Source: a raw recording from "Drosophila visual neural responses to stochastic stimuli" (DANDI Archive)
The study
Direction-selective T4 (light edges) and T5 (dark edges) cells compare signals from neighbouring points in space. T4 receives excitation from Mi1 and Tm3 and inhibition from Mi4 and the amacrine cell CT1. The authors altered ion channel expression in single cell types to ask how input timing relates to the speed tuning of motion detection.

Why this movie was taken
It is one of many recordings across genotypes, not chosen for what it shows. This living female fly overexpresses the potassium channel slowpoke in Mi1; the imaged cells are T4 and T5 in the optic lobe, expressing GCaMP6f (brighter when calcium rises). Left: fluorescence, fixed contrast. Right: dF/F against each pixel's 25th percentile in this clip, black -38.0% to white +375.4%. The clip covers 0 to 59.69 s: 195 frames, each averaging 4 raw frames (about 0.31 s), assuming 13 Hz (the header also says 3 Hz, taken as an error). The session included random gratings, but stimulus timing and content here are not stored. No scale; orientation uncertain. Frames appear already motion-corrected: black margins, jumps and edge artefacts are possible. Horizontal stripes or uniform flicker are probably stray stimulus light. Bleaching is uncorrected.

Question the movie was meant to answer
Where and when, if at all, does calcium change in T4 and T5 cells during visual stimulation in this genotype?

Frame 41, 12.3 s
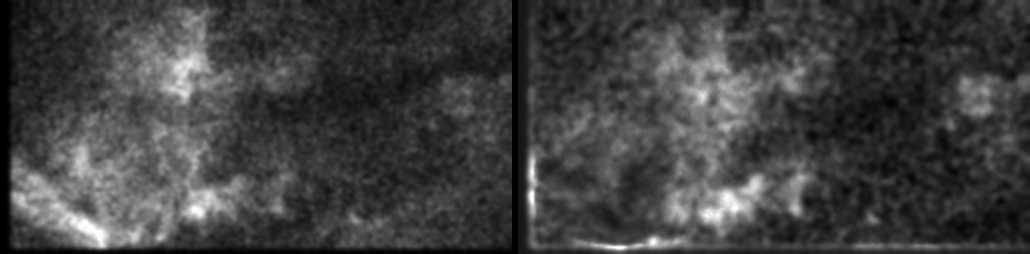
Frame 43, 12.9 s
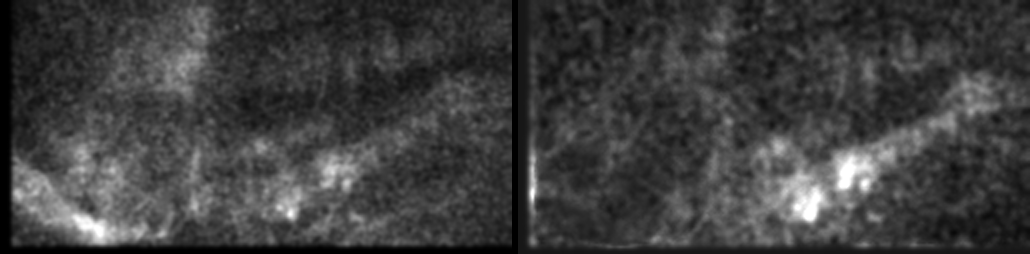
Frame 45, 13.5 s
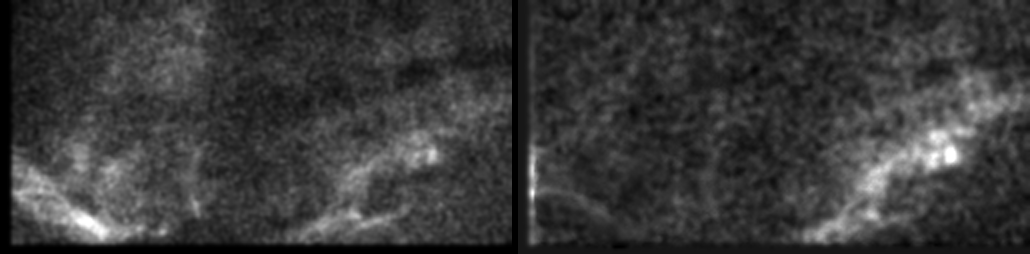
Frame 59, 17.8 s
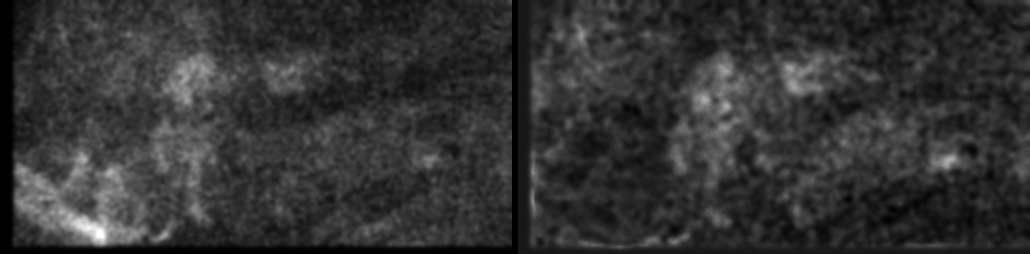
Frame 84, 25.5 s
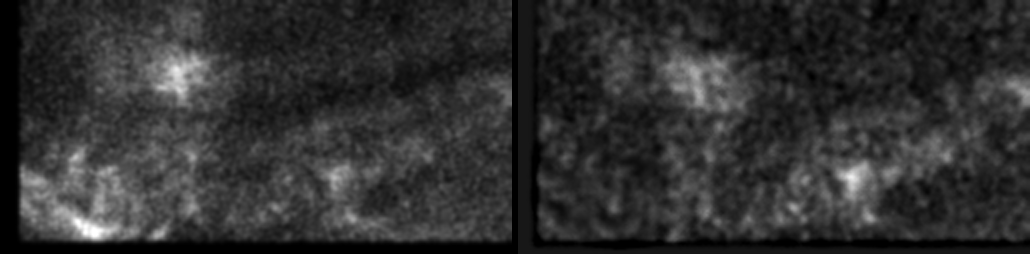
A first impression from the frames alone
Two adjacent parallel T4/T5 layers carry calcium passages in opposite directions, twice each. Frames: the peak runs away from the margin band along the strip at 12.3-14.2 and 24.3-26.5 s, and toward the margin band along the neighbouring band at 32.6-35.1 and 44.9-47.4 s. While one layer is strong the other is weak, and the margin band stays nearly in place. Knowledge: T4/T5 subtypes with opposite preferred directions end in adjacent lobula plate layers. Inference: this single plane probably contains two opposed layers that stay direction selective despite Mi1 slowpoke. The recording could therefore give speed and direction selectivity in one fly. The layer arrangement itself is known.

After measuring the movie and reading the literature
Two fly brain layers prefer opposite motion directions
In this fly's motion-sensing brain region, two neighbouring bands of nerve endings light up in sweeps, one band mainly when the sweep runs one way and the other mainly when it runs back, and other flies, including a genetic control, show the same at the same times, as the well-known layered map of motion direction predicts.

What is missing comes first: without the stimulus log, a layer marker or a depth stack, the stimulus direction and the names of the layers cannot be tested.

T4 and T5 axon terminals form a stack of layers in the lobula plate. Each layer prefers one direction of image motion, and neighbours can prefer opposite directions. The first reader saw four calcium passages in this fly, two along each of two parallel bands, running opposite ways. The pixels confirm 4 of 4.

After registration, A and B fill a lower band, and C and D a parallel upper band about 26 native pixels away, next to the dark gap. Position-time plots show oblique streaks. In the preferred band, peak time and position correlate at 0.98, 0.99, -0.995 and -0.99, and that band is 2.4 to 3.9 times stronger than its neighbour. Bands defined on one pair of passages predict the other; no spatial shift of the maps does as well in 1000 tries. A simpler statistic fails for C, probably because of a late signal at the right edge.

The weaker band's faint signal travels with the strong one, which suggests that the stimulus reverses and the layers select. Spill-over and a small null-direction response cannot be separated.

A focal change is unlikely: shifts stay under about 4 pixels and resting images correlate at 0.85-0.94. Frame averaging and smoothing could blur these sweeps but not make them.

Five other movies were opened. The layer swap is clear in 3 of 5 (738, 946 and control 628), weaker in control 3230, and unresolved in the CT1-RNAi fly, where a wrong grouping fits better. Travel has the expected sign in 19 of 20 passages, although only 7 of 20 are significant singly. All 5 are locked in time to this movie, so the events follow a shared stimulus sequence, probably moving edges or bars; its content is inferred.

The core interpretation is supported: the plane contains two opposed, direction-selective bands, most likely lobula plate layers. 'Despite Mi1 slowpoke' carries little weight, because a control shows the same and T5 could carry the signal.

As biology this is known. The nearest paper opened, PMC8769539, maps opposed layers in the same kind of recording; gratings and other circuit manipulations have also been used. Only the genotype is left as new. The source paper could not be opened, and its abstract does not describe this. The practical use is that the six clips share an opening stimulus sequence, so their layers may be mapped from the first minute.

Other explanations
1. Depth or plane change between 26 and 32 s. For: lower-band passages come before it, upper-band ones after. Against: resting images correlate 0.85-0.94, shifts are small, upper-band spots are active before it, and 3 of 5 other flies clearly swap at the same frames. No z-stack, so not fully excluded; about 2%.

2. One stimulus direction throughout, with intrinsic waves. Against: the weaker band travels with the strong one and 5 of 5 other flies are time-locked. About 1%.

3. Bands separated by ON versus OFF polarity, not direction. Against: both T4 and T5 subtypes end in each lobula plate layer. Polarity is unknown and perfectly confounded possibilities remain; about 4%.

4. Different neuropils (for example dendrites versus terminals). Against: contiguous, parallel bands under one gap. No marker; about 3%.

5. Processing artefact. The averaging of 4 raw frames and 1 px smoothing blur time and space but cannot create opposite-direction sweeps in separate bands; baseline division affects only the right panel, and I measured the fluorescence panel. Moved-back raw frames (5 of 780) affect single frames such as 115. The excerpt of 60 s limits the count to two passages per direction. Under 1%.

The weak other-band signal may be optical spill-over or a null-direction response: A/B show a small local maximum there, C/D do not. Unresolved.

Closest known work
Nearest: PMC8769539 (opened by passages). GCaMP6f in T4/T5 axon terminals, ON and OFF edges, layers A and B tuned to opposite directions, retinotopic organisation. Same preparation and principle; differs in having no slowpoke manipulation and in showing tuning maps.

PMC7069908 (opened by passages): review; four T4/T5 subtypes, one per lobula plate layer, one per cardinal direction; calcium maps attributed to Maisak 2013.

PMC5047565 (opened by passages): GCaMP5 T4/T5 terminals; motion in four directions activates separate sublayers. Uses gratings.

PMC13211874 (opened by passages): layer-sorted T4/T5 direction selectivity after blocking C2/C3. Same kind of assay, different manipulated cells.

Left as new: only the genotype, and it shows nothing a control does not.

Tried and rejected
Focus or registration cause: no sign of adequate size.
Genotype difference: control 628 shows the same and 3230 a weaker version.
Sweep speeds across genotypes: not compared, since scale, stimulus and frame rate are uncalibrated.
T4/T5 or ON/OFF assignment of A versus B or C versus D: not claimed.
Measurements against: argmax statistic for C in this fly; A in 738 has the wrong sign in a check (-0.33) and near zero in a check (0.06); 738 B (0.15) and 628 B (0.07) are near zero; C and D in 3230 (-0.03, -0.10; -0.45, -0.48, not significant); 768 C and D not significant; in 768 the wrong grouping AC|BD scores higher than AB|CD (1.03 vs 0.50); in 946 the C-D map correlation is only 0.14.

